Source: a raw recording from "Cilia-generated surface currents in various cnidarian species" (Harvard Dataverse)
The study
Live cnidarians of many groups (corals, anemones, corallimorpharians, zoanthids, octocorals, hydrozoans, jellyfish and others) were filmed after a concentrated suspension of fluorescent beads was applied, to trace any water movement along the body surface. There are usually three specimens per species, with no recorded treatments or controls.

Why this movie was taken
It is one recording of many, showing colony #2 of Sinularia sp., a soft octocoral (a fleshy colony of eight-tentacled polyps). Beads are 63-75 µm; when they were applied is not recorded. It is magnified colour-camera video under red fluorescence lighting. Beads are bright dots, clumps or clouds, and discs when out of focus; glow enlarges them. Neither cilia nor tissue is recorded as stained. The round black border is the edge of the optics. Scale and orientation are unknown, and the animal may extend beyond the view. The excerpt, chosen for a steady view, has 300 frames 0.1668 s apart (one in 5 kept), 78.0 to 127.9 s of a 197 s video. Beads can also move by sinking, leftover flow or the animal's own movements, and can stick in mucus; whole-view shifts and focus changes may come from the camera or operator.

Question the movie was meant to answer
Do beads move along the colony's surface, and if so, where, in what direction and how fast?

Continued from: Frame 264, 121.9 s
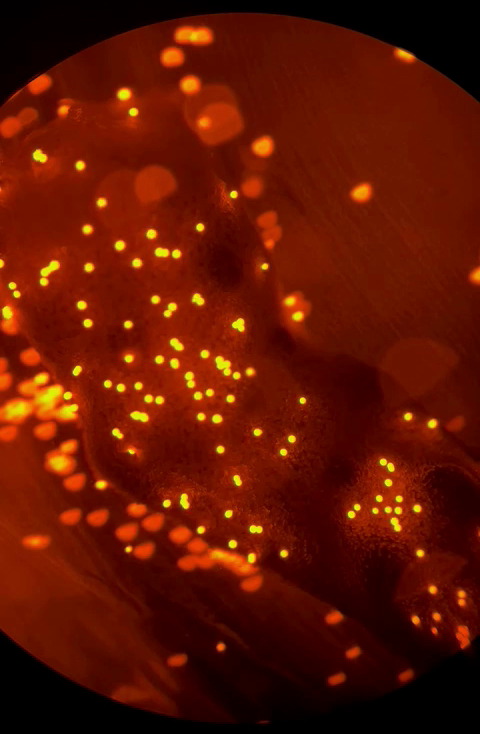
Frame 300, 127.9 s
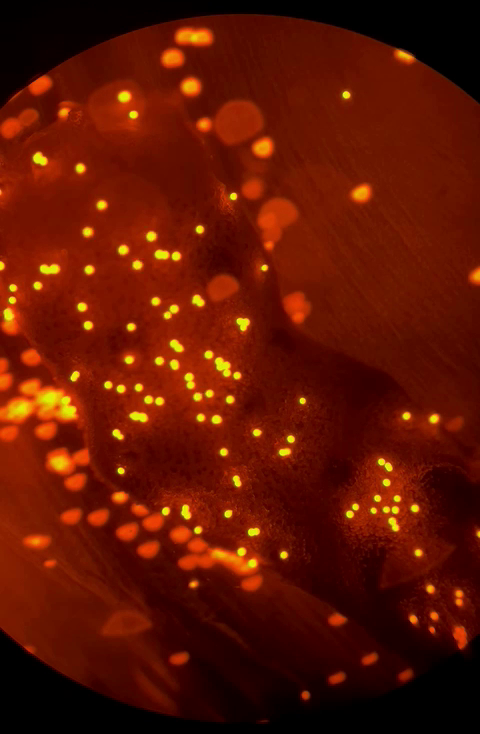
Beads turn above the colony and come back closer to focus, so the recirculation probably overturns in depth. Two returning discs shrink and sharpen while speeding up from about 0.12 to 0.17–0.19 mm/s, whereas one inward-moving bead blurs further at about 0.26 mm/s. Container-scale flow, perhaps from uneven warming, explains this better than the epithelium does.

At about 123.3 s the coenenchyme gives up a bead it had held in a small dark pit, where its glow lit the surrounding tissue. The bead starts at roughly 0.16 mm/s, slides one and a half diameters toward the flank margin in about a second, then creeps on near 0.015 mm/s. The pit may be a retracted polyp's opening. Slow squeezing by the shortening tissue, mucus giving way or expulsion by the polyp could have freed the bead, but no tentacle or mouth is resolved. The chain that swung at 121.6 s returns to level over about three seconds, as an elastic mucus link or relaxing tissue might.

The sinking bead slows further, from about 0.13 to 0.10 mm/s, and ends against a settled bead; capture is not yet shown. The outward creep now looks more like rolling downslope: two beads at the far margin blur into a settled cluster, and another blurs as it edges over the flank margin at 0.03 mm/s.

Most other coenenchyme beads stay with the slowly shortening tissue. Coordinated ciliary transport is not evident across this excerpt, although weak local transport cannot be excluded.

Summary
This *Sinularia* colony shares fleshy coenenchyme among many small polyps, none visibly extended. Two things move beads around it: overlying water and, far more slowly, the surface itself. From 78 to about 98 s, suspended beads cross the flank and spread off the lobe, typically at 0.1–0.2 mm/s, and generally more slowly close to tissue. From 98.5 s, strongly defocused beads travel the opposite way, then turn and come back by 121.9–127.9 s, so the water probably recirculates through the container. Most beads on the coenenchyme hold their places among neighbours, through mucus or simple resting contact. A minority creep outward near both margins at about 0.01 mm/s, and one leaves a pit in the tissue abruptly at about 123.3 s.

The colony is not quite still. Between 78.0 and 127.9 s, beads and tissue texture on the second mound shift together toward the lobe by about one bead diameter, and those on the upper lobe shift along it toward its middle by about one and a half. The distance between upper lobe and mound falls steadily by about 4%. Most beads off the tissue converge by only about 1%, mainly after 98.5 s, so slow contraction is likely, at about 2–3 µm/s.

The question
The movie answers this partly. Beads clearly move over the colony, but most of the fast travel (about 0.1–0.3 mm/s) is in water above it, in directions that differ between layers (78.0–89.7 s, opposing streams at 104.9 s). In black corals, cilia drive similar speeds, but fastest next to the epithelium (PMC13319206); here beads near the tissue are generally the slowest. Along the surface, most beads stay put. Some creep outward toward both margins: a pair at the lobe's far margin moves steadily from 78.0 s and by 127.9 s has blurred into a settled cluster there, as if it had rolled over the edge. Average speed is about 0.01 mm/s or less. Rolling, sliding mucus or weak cilia could cause this. Coordinated ciliary transport is not evident, and unknown bead heights prevent excluding it.

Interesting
1. The lobe and second mound draw slowly together throughout. This could be muscular contraction or fluid loss from gastrovascular canals, perhaps in response to handling or beads. Two other *Sinularia* colonies filmed the same way show no comparable convergence. I am fairly confident of the movement, less of its cause; tilt could mimic it. Test: map tissue landmarks from two angles, with and without a muscle relaxant.

2. A touching bead group on the central lobe shifts about two diameters toward the far margin as a unit, mostly after 89.7 s, past neighbours that move less. This suggests a mucus raft, perhaps part of surface cleaning. The movement is clear, the mechanism uncertain. Test: label mucus, then change the colony's tilt and block cilia separately.

3. A bead held in a small dark pit for 45 s slips out within about a second at 123.3 s. If the pit is a retracted polyp's opening, the polyp or the shortening tissue may have expelled it. The release is clear, the cause a guess. Test: film pits at higher magnification with beads placed in them.

4. The flank clump gains beads between 98.5 and 104.9 s and stays larger and denser to 127.9 s. Sheltered water or mucus may make this edge a particle trap. I am fairly sure of accumulation, unsure of biological control. Test: compare living tissue with an inert cast, counting captures under controlled flow.

